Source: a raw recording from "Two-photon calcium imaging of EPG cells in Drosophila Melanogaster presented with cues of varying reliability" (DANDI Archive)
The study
The authors image EPG neurons, the head-direction (compass) cells of the fly central complex, in head-fixed Drosophila walking on an air-supported ball. They ask how cue reliability shapes the head-direction signal and how cues are combined and learned.

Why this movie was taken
It is one of many recordings across flies and cue conditions; this stretch had the most turning of three random ones and may be uneventful. Adult female fly 33 (60D05/GCaMP7f) has a bright stripe and wind together, both in closed loop, moving with its own turns. The protocerebral bridge runs across the frame; each half maps the full circle of directions. GCaMP7f brightens with calcium, a proxy for activity. Top: fluorescence, mean of 12 two-photon planes, so depth is lost. Bottom: rise above each pixel's 20th percentile in this clip, more smoothed; steady signal is removed and leftover brain movement can appear. Three volumes are averaged per frame, about 0.33 s apart; 183 frames, 0 to 59.48 s. Rotated, possibly mirrored, motion-corrected; contrast fixed; scale not recorded. Ball heading (cumulative degrees): near 0 until 6 s, 81 at 9 s, 109 at 15 s, 259 at 19.5 s, 222 to 299 until 42 s, then 258 to 351, ending at 312 (58.5 s).

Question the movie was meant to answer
How is activity distributed along the bridge over time, and how, if at all, does it relate to the fly's turning when both cues are present?

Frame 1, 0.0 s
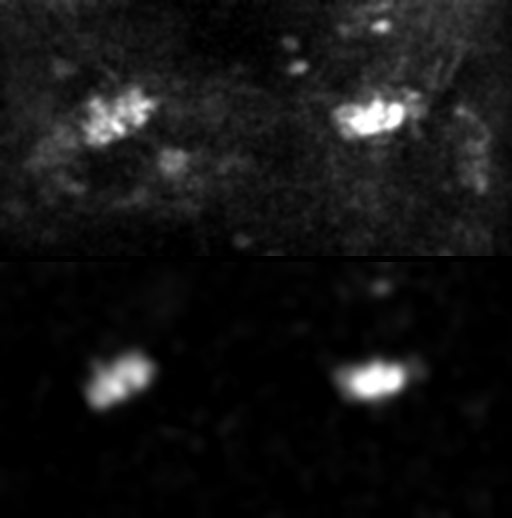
EPG neurons form the fly's compass. Each has dendrites in one wedge of the ellipsoid body, out of view here, and sends an axon to a glomerulus of the protocerebral bridge, so each half of the bridge carries its own copy of the heading circle. From other work, recurrent excitation and broad inhibition, partly through Δ7 neurons in the bridge, confine activity to one bump on the ring. Turning signals, via PEN neurons, push that bump around, while visual and wind inputs, via ring neurons, anchor it. Here stripe and wind both follow the fly's turns, so the question is whether the bump tracks heading with both cues present.

At the start the ball heading is near zero, and the compass already holds one compact state: GCaMP7f reports high calcium in one patch of neighbouring glomeruli in each half, the paired bumps expected of a single heading estimate. The glomeruli between the patches and toward the lateral tips are dim, consistent with strong inhibition away from the bump. One patch is brighter, which could reflect expression or depth as easily as activity. Both stand well above their low-percentile baseline, so these glomeruli must be quieter for some of the clip. Small round spots off the bridge are probably cell bodies.

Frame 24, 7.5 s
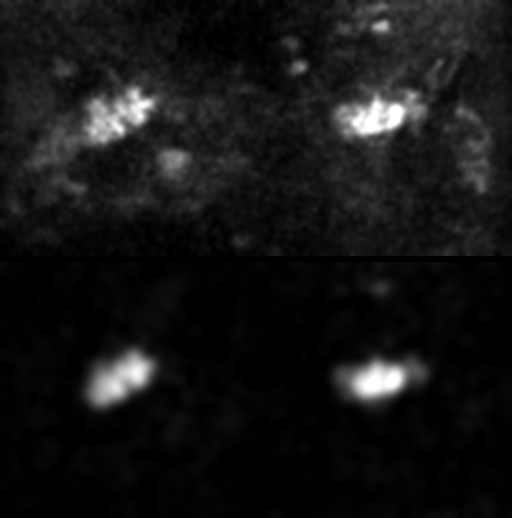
The compass held its heading estimate while the fly faced one way: both EPG bumps stayed over the same glomeruli through about 6 s, as expected if recurrent excitation and steady stripe and wind input pin the bump.

Its strength was less stable. GCaMP7f fell in both halves together between about 1 and 3 s, then recovered by about 4 s without a change of position. A shared dip suggests less drive to the same EPG cells. In other work bump amplitude rises when flies are more active and turn faster (PMC5440168, PMC9729112), and here heading changed by less than 10° through 6 s, so the fly may have paused, but walking speed is not given. A small spot off the bridge faded and returned more slowly, which supports it being a soma of an active EPG cell.

From about 6.5 to 7.2 s weight leaned slightly the same way along the bridge in both halves, by 10 to 15° if each half spans 360°: toward the midline in the dimmer patch, laterally in the brighter one. By 7.5 s, with the fly 20° into a turn, this lean was already fading. The lateral shoulder was similar near 5 s, so this is not yet clear movement.

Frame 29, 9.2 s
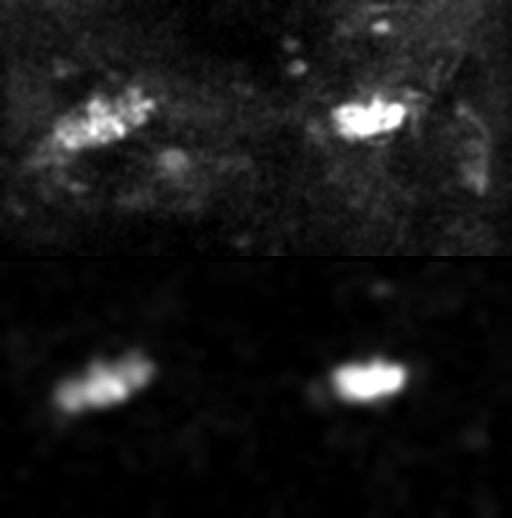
The compass is now rotating with the turn: EPG activity is moving onto neighbouring glomeruli in the same direction along the bridge in both halves. Until about 8.2 s the bumps mainly tightened. From 8.5 to 8.8 s, the dimmer patch recruited a glomerulus on its lateral side while its medial end weakened, and the brighter patch strengthened toward the midline as its lateral shoulder faded. Matched shifts are expected if both halves read out one moving bump. This direction is opposite to the slight lean near 7 s, so that lean was not the start of the rotation.

Turn-driven PEN input probably excites EPG cells ahead of the bump, with inhibition silencing those behind; the moving stripe and wind would push the same way. The ball has turned about 80° by 9 s, yet the patches have mostly widened: the bump's centre has shifted only about 25°, half a glomerulus. Slow GCaMP7f decay could keep the trailing side bright, or the compass may lag or under-rotate.

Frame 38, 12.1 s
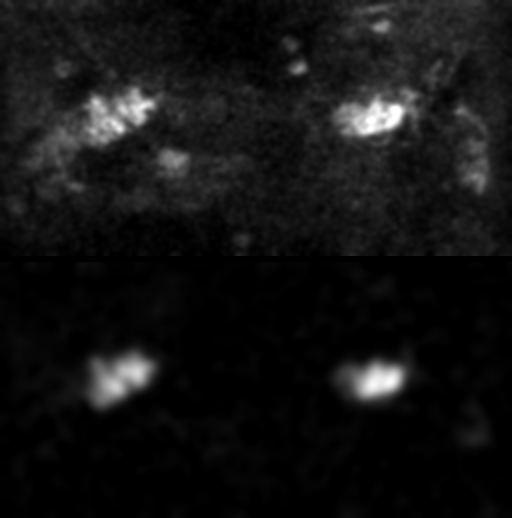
The compass has given back the glomeruli it had just recruited: EPG activity shifted back along the bridge, opposite to its 8.5 to 9.2 s movement, in both halves. In the dimmer patch the lateral glomerulus faded steadily from about 9.8 s and was nearly silent by 11.8 to 12.1 s, leaving activity nearer the midline. In the brighter patch the medial end weakened while the lateral part stayed bright, and peak GCaMP7f fell. Matched losses again suggest one bump, here narrowing by withdrawal rather than by recruiting new cells.

The fly turned back a little at the same time: heading reached 89° at 10.5 s and fell to 69° at 12 s, about the same 20° as the bump's retreat, so PEN input during this small reversal is the simplest cause. But the bump is now back at its starting cells while the fly still faces about 70° from its starting heading. The compass therefore never made up the first turn and has slipped against heading by roughly 70°, although both cues moved with the fly. Weak turning input, or cue input holding the bump in place, could explain the slip.

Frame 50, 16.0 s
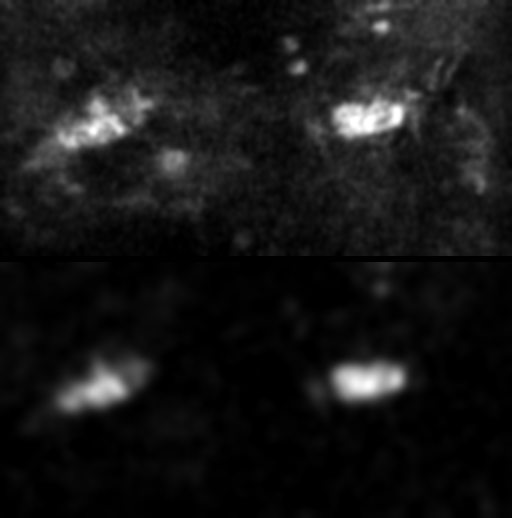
The compass is rotating again, in the direction it briefly took at 8.5 to 9.2 s, and this time the trailing EPG cells are falling silent. The bump first finished its backward lean: through 13.4 s GCaMP7f rose toward the midline in the dimmer patch and stayed lateral in the brighter one. By about 14.1 s the weight had returned, and the bump then held nearly still until 15.4 s.

The step came by 16.0 s, in under a second. The dimmer patch gained a lateral glomerulus while its medial end dropped sharply, and the brighter patch strengthened medially, with faint activity in the next glomerulus toward the midline. Gain ahead with loss behind indicates true displacement, probably PEN-driven excitation plus inhibition; the rapid loss also argues against slow indicator decay hiding movement at 9 s.

The fly was already turning before the bump stepped: heading rose from 74° at 13.5 s to 109° at 15 s and 155° at 16.5 s. The bump therefore joined this turn late, which again suggests that turning input was at first too weak to overcome whatever held it. Increasing heading accompanied the same bump direction near 9 s.

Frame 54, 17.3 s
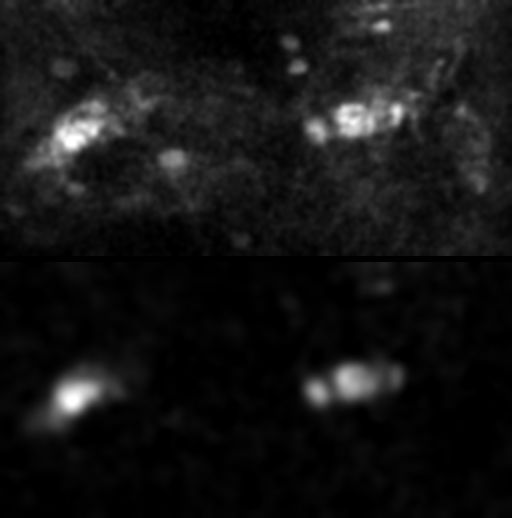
The compass keeps rotating in the same direction, and the bump has now moved onto new EPG cells in both halves. Activity built up ahead gradually: from 16.0 to 16.7 s the dimmer patch strengthened at its lateral end as its most medial glomerulus faded out. In the other half, the next glomerulus toward the midline rose from faint. The handover then sped up. By 17.0 to 17.3 s that medial glomerulus was strongly active, the trailing lateral cells had dimmed, and the dimmer patch had condensed laterally with weak recruitment beyond it.

Recruitment preceding the sharpest loss fits excitation ahead of the bump, probably from PEN neurons, before inhibition silences the cells behind. Shifting stripe and wind input could do the same and cannot be separated here. The shift since 16.0 s is about 35°, a little under one glomerulus, while heading climbs quickly from 155° at 16.5 s to 225° at 18 s, so the bump follows the turn but still falls behind it.

The formerly dimmer half now has the brighter peak, so that contrast was not a fixed difference between the halves; it probably depends partly on which glomeruli are active.

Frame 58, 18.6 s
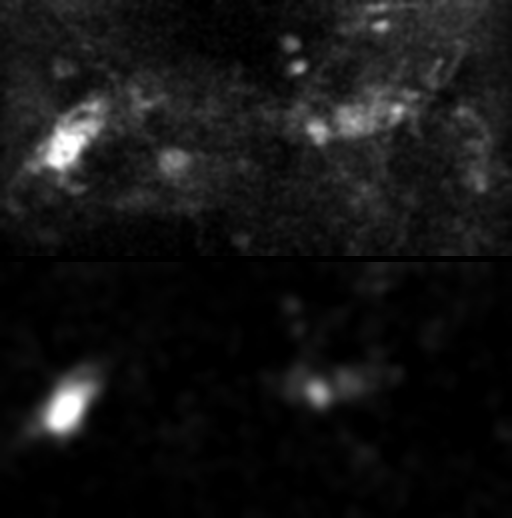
The compass is still rotating in the same direction, now more by silencing the cells behind the bump than by recruiting many new ones. In one half, EPG activity slid laterally and its medial shoulder was nearly gone by 18.0 s; the lateral cells brightened strongly to 18.3 s, then levelled off. In the other half, the central and lateral glomeruli faded steadily, leaving the glomerulus recruited by 17.3 s as the peak, with weak activity appearing nearer the midline. The matched displacement again fits one bump, probably driven by PEN input with inhibition trimming its trailing side.

The halves now differ sharply in strength, although their shift agrees. Expression, depth or baseline differences among the newly active glomeruli could explain this, as could truly unequal activity.

The added shift is about 30°, less than one glomerulus. Since 15 s the bump has moved about 90°, whereas the fly had turned at least 115° by 18 s and was still turning. Some of this gap could be lag, but it adds to the slip left by the earlier turn, so the compass is probably under-rotating.

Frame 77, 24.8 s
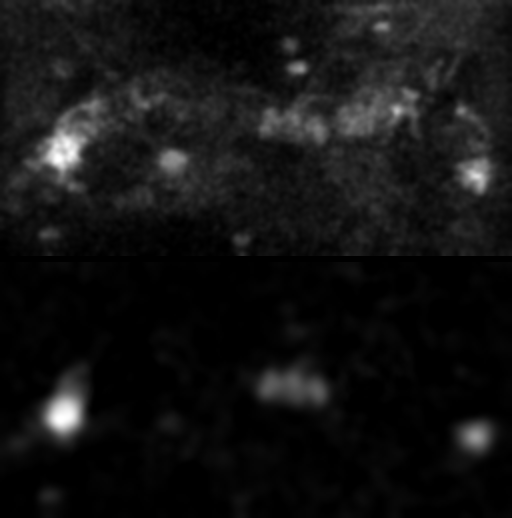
The compass reached a limit near the end of the big turn, drifted back, then rotated forward again past the point where the ring wraps around the bridge. At 19.6 s, close to the 259° heading, the EPG bump was at its farthest forward position so far, yet only about 115° from its start. From 20.6 to 23.9 s it retreated gradually: one half regained its trailing lateral glomerulus, which came to outshine the medial one, while activity in the other half slid back toward the midline. The fly had turned back too, to 226° at 22.5 s, so the roughly 35° retreat matches the turn in size but outlasts it.

By 24.8 s, within a second, that regained glomerulus was silenced and neighbours nearer the midline were recruited. A separate patch lit up at the same half's lateral tip, while the opposite half's bump condensed laterally. Because each half maps a full circle, its medial and lateral ends encode neighbouring directions, so this is probably one bump straddling the seam, not a second heading. Weak tip activity near 19.6 to 19.9 s supports this. Heading rises from 226° to 263° between 22.5 and 25.5 s, so renewed forward turning, driving PEN input, is the likely cause.

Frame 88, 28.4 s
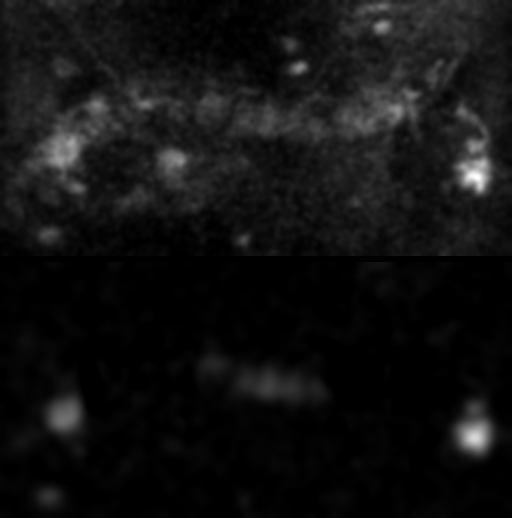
The compass keeps shifting forward across the seam, but now gradually and without a turn to explain it. In the half whose bump had condensed laterally, EPG activity at the lateral tip fades steadily from 24.8 s. From about 26.8 s, a faint glomerulus appears near that half's medial end and strengthens through 28.4 s. In the other half, medial activity weakens while the lateral tip brightens, mostly after 26.1 s, and a small spot just inward of it lights up by 28.4 s.

Loss at opposite ends of the two halves, with gain at the complementary ends, supports one bump wrapping around rather than a second heading. The central activity spreads close to the midline, so I cannot assign every part to a half.

Heading stays within 2° (263° to 261°) from 25.5 to 28.5 s, yet the bump moves by about 35°, nearly one glomerulus. The samples are 1.5 s apart, so brief wobbles could be missed, but net turning cannot drive this. The drift carries the bump toward the position its starting alignment with heading predicts, so stripe or wind input may be slowly pulling it back. The attractor may also simply have slid while weakly driven.

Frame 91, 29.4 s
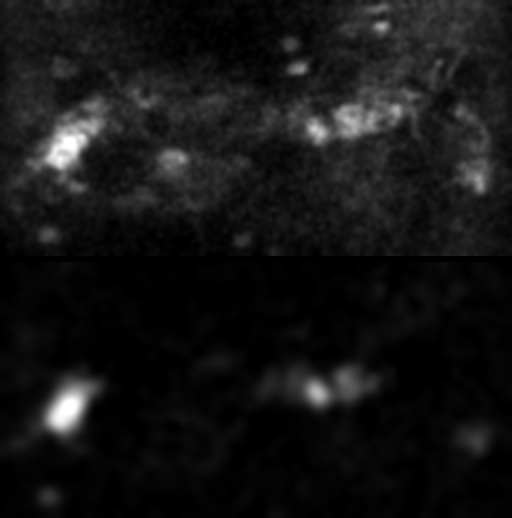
The compass has reversed: in about a second the EPG bump moved back across the seam, undoing the slow forward wrap of the previous 3 s. The half whose lateral tip had been fading regains strong GCaMP7f there by 29.1 s, and by 29.4 s activity spreads into neighbouring cells toward the midline, while its faint medial glomerulus fades. The other half shows the complement: its lateral tip dims sharply after 28.8 s, while its medial activity strengthens and shifts laterally, reaching a further glomerulus by 29.4 s.

Opposite changes at the two ends of the two halves again fit one bump crossing the seam. The first tip begins brightening by 28.8 s, before the other falls, suggesting that excitation of new cells precedes silencing of the old ones.

The fly is turning back: heading falls from 261° at 28.5 s to 242° at 30 s, so PEN-driven rotation is likely, with stripe and wind moving too. The bump moves roughly 55 to 60° by 29.4 s, however, about three times the fly's turn by 30 s. The turn may have triggered a jump that also undid the preceding drift, which ran without any turn.

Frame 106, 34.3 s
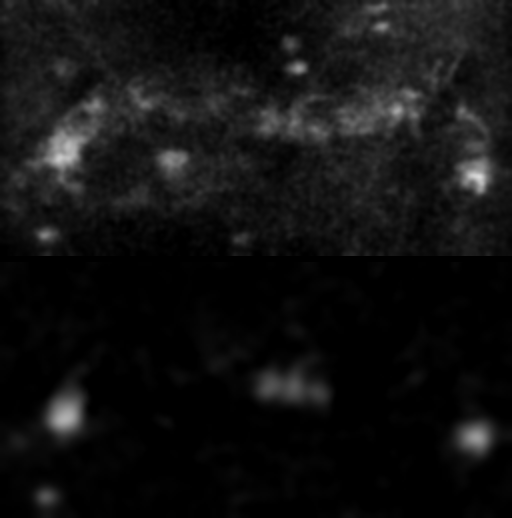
The compass rocked back and forth across the seam, then crossed it forward and stayed there. EPG activity first continued its backward shift to 30.1 s, with the more lateral glomerulus of the medial patch strengthening and that half's lateral tip nearly silent. It jumped forward by 30.7 s and returned backward by 32.0 s. Between 32.7 and 33.3 s the bump jumped forward: the lateral glomerulus fell silent, weaker activity spread toward the midline, and the same half's tip lit up. By 34.3 s that tip was brighter still, while the opposite half's tip had narrowed and dimmed.

The reciprocal changes again fit one bump crossing the seam, and argue against brain movement. The slower trend follows the fly: heading falls from 242° at 30 s to 222° at 31.5 s, where the bump is backward, then rises to 261° at 33 s and 299° at 34.5 s as it goes forward, so turning input through PEN neurons is the likely cause. The brief excursion at 30.7 s runs against the falling heading; a turn shorter than the heading samples, or jitter against the cues, could explain it. Peak GCaMP7f is now lower, perhaps because activity is split across weaker glomeruli or because drive has fallen.

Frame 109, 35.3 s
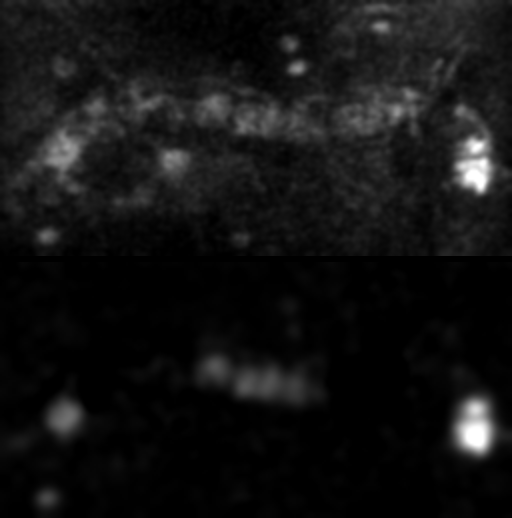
The compass continues its forward rotation across the seam, and the bump now sits mainly beyond it. In the half whose lateral tip lit up last time, EPG activity there rises steeply by 34.6 s, and the next glomerulus toward the midline switches on and strengthens through 35.3 s. The opposite half shows the complement: its lateral tip fades steadily, while weak central activity extends into a further glomerulus on that side and thins at its other end.

Gain ahead precedes most of the loss behind, again fitting forward excitation, probably from PEN neurons, followed by inhibition of trailing cells. The newly active glomerulus makes this displacement, not just a rise in amplitude. The turn fits: heading climbed 77° between 31.5 and 34.5 s, and the bump has moved about 90° between 32.0 and 35.3 s. Over this turn the compass rotates by nearly the right amount, though from a starting point already displaced from its original alignment. It peaks just after the highest sampled heading (299° at 34.5 s, 279° at 36 s), which may be a short lag.

The strong tip also shows that the low peak at 34.3 s was brief, probably because activity was split during the crossing. The two halves agree in direction but remain very unequal in GCaMP7f, so brightness alone is a poor guide to bump strength.

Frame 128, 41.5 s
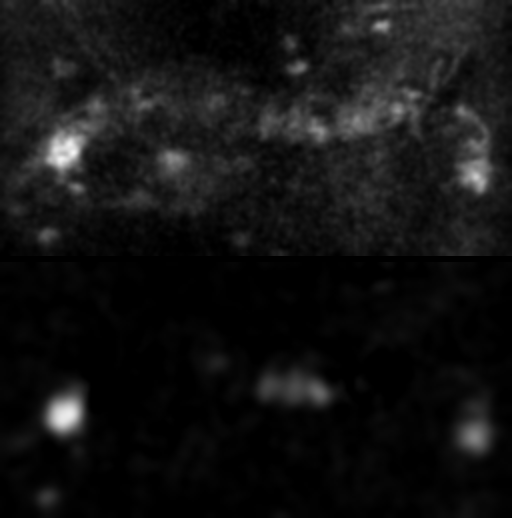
The compass has swung back across the seam, in a step of about a second after several seconds of weak, nearly stationary activity. From 35.3 to 37.3 s the EPG bump eased backward by about 20° as the recently lit lateral tip lost much of its GCaMP7f, its inner glomerulus most of all; the fly turned back by a similar amount, from 299° at 34.5 s to 274° at 37.5 s. By 38.6 s that inner glomerulus had partly recovered and the opposite tip had dimmed, a small forward return. The bump then stayed put to 40.5 s, weak in both halves, while heading held at 274° to 272°. These glomeruli were brighter while the fly was turning at 35.3 s, so lower turning drive is a plausible cause, but walking speed is not given.

By 41.5 s the opposite tip had brightened strongly, the inner glomerulus had nearly gone silent, and the central activity had strengthened and shifted toward the half with the fading tip. These complementary changes fit one bump moving backward to straddle the seam, not a uniform gain in activity. The fly did turn back, but by only 14° between 40.5 and 42 s. PEN input may have started the step, yet the bump has moved about 45°, more than the sampled turn explains.

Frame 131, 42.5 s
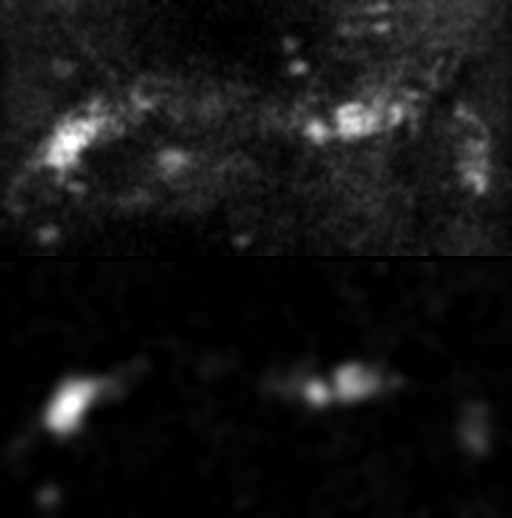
The compass kept rotating backward after the step at 41.5 s, and the EPG bump has now left the seam. In the half with the strong lateral tip, activity spread toward the midline by 41.8 s and reached further inward by 42.5 s. In the other half, a medial glomerulus brightened first; its lateral neighbour then rose from faint to strong by 42.5 s, while the most central activity and the far tip faded. The two halves thus shifted the same way along the bridge, again fitting one bump. New cells gained GCaMP7f before the far tip had fully dimmed, so excitation, probably from PEN neurons, seems to lead inhibition.

The turn back is too small to account for this. Heading falls only from 272° at 40.5 s to 258° at 42 s, and by 43.5 s it has risen to 300°, whereas the two backward steps together move the bump about 90°. Unless a brief turn was missed between samples, the bump has outrun the fly or is slipping against stripe and wind.

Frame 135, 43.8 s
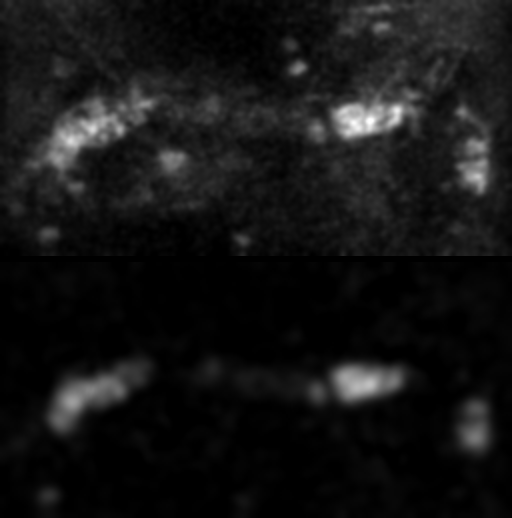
The compass flicked forward, then resumed its backward movement without fully silencing the forward cells. EPG activity was stable to 42.8 s. By 43.1 s, activity withdrew laterally in one half; in the other, the newly recruited medial patch dimmed, central activity grew and the lateral tip brightened strongly. These matched changes fit one bump moving toward the seam, and the fly was turning forward, from 258° at 42 s to 300° at 43.5 s, so PEN input could have driven the flick.

By 43.8 s, activity had extended toward the midline again in the first half, while in the other the medial patch recovered and spread laterally, past its 42.5 s extent. Yet the far tip stayed bright and its inner neighbour switched on by 43.5 s, during the reversal. Slow GCaMP7f decay cannot explain that gain, so the single-bump account fits less well here; the bump may have broadened or briefly split as opposing PEN or cue inputs competed. The other half offers only a weak medial counterpart.

Heading keeps rising across these samples, to 347° at 45 s. The forward cells are therefore the ones the turn should recruit, and the backward spread of the main patch runs against the turn.

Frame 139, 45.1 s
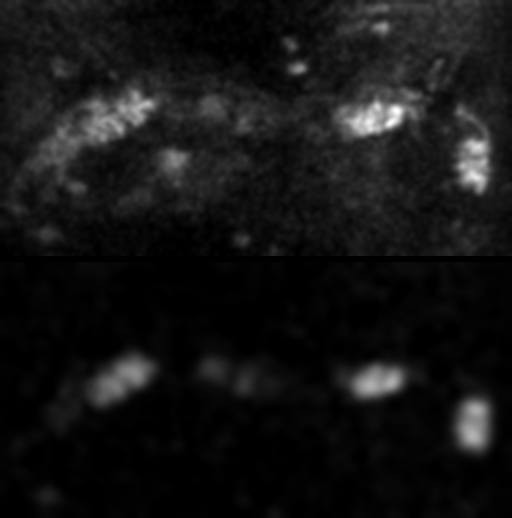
The compass now holds two active regions in each half of the bridge instead of one clean bump. The main EPG patches kept moving backward. In one half the lateral-tip cells faded steadily and activity condensed toward the midline. In the other, the most medial cells had largely faded by about 44.4 s and the medial patch lost its inner edge by 45.1 s, leaving its lateral part.

Meanwhile that second half's far tip brightened, mostly by 44.4 s, then stayed strong as its inner neighbour caught up, and its expected counterpart, weak activity near the first half's medial end, became clearer. The split at 43.8 s has therefore persisted, and in both halves.

The cells at the seam between the regions fell silent, so this is not one bump straddling it. The peaks lie about 145 to 155° apart, and heading suggests what each may represent. At 347° (45 s) the fly is nearly back at its starting heading, and the main peak lies over the starting cells. The second peak lies where the bump would be if it had followed this forward turn from its displaced position. Turning input carrying the old estimate may thus be competing with cue input restoring the original one; that is inference. Inhibition normally suppresses a second peak. One broad bump interrupted by poorly labelled or poorly imaged glomeruli is an alternative.

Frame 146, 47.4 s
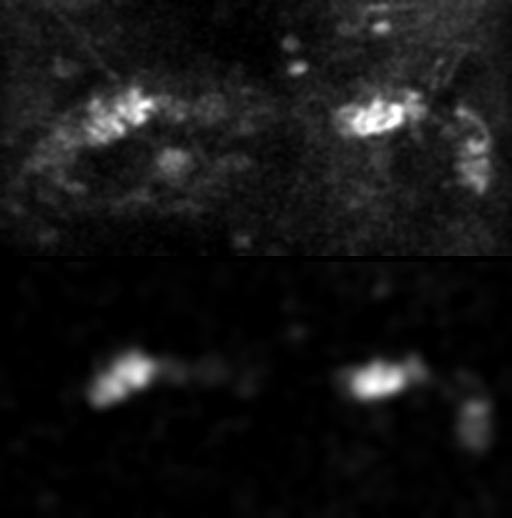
The compass has largely settled its competition: the second EPG peak is losing out in both halves while the main bump strengthens where it was. The far tip stayed strong until 45.4 s, then faded to a weak remnant by 47.4 s, as did its weak counterpart near the other half's medial end.

On the way, the main bump spread backward by about 46.4 s, toward the midline in one half and laterally in the other, with weak activity filling much of the gap between peaks. It then mostly withdrew; a lateral shoulder persists in one half, while GCaMP7f rose in both core patches, consistent with recurrent excitation favouring one peak as inhibition suppresses the other.

The silent gap cells between the peaks can evidently signal, so poor labelling or imaging now looks a weaker explanation for the split. The brief spread matches a turn: heading drops from 347° at 45 s to 312° at 46.5 s and is back at 351° by 48 s, as the spread withdraws. The surviving peak thus already seems to follow the fly, probably through PEN input, although attempted merging of the two peaks could add to the bridging.

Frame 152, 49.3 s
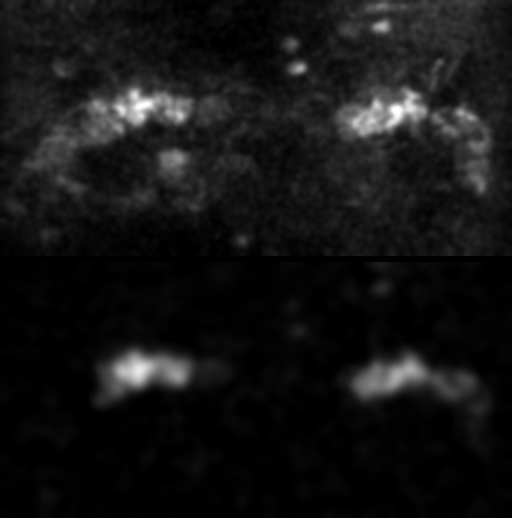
The compass finished suppressing its second peak, then rotated backward as a single bump. From 47.4 to 48.7 s the main EPG patches held their place at high GCaMP7f while the far tip kept fading. Its weak counterpart near the other half's medial end was almost gone by 48.4 s, fitting inhibition from the winning peak.

The step began weakly at 49.0 s and was clear by 49.3 s. In one half a glomerulus nearer the midline switched on strongly while the trailing lateral cells dimmed. In the other, the lateral shoulder and the next glomerulus toward the tip rose as the core weakened. New cells lit before the old ones fell silent, again suggesting excitation, probably through PEN neurons, ahead of inhibition. The lower, broader peak probably reflects activity shared across the handover.

These are the cells briefly bridged near 46.4 s, now recruited far more strongly. The fly turned the same way: heading fell 59°, from 351° at 48 s to 292° at 49.5 s, and the bump moved about 50° between 48.4 and 49.7 s. The compass now rotates by about as much as the fly does, and from its starting alignment: near 360° of heading it lay over its starting cells.

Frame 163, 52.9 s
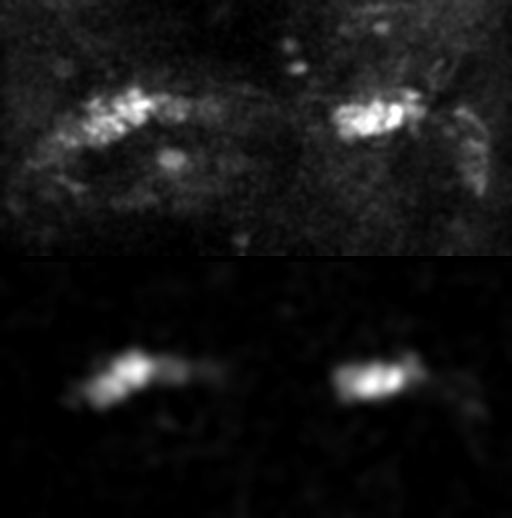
The compass wavers around the fly's heading, and its net movement is forward, partly undoing the last backward step. The EPG bump held until about 50.7 s, as did heading (292° to 295°). At 51.0 s it shifted forward: one half's lateral cells brightened again as its medial shoulder weakened, and the other half's core strengthened while activity toward the tip faded. From 51.3 to 52.3 s it slipped backward and broadened; the medial shoulder grew, activity reached the other half's lateral tip, and the peaks fell. By 52.9 s it had jumped forward again. The lateral cells recovered in one half, the other half gained activity on its medial side, and the backward shoulders dimmed. The peaks are now sharper and brighter, consistent with recurrent excitation concentrating the bump as inhibition trims its rear.

The forward trend fits the fly, whose heading rises from 295° at 51 s to 315° at 52.5 s and 325° at 54 s, probably acting through PEN neurons. The backward slip at 52.3 s, about 25°, does not match the rising heading samples. It could be a brief unsampled turn or jitter of the attractor. Either way, the bump stays within about 25° of where its starting alignment predicts, so the compass is now tracking heading.

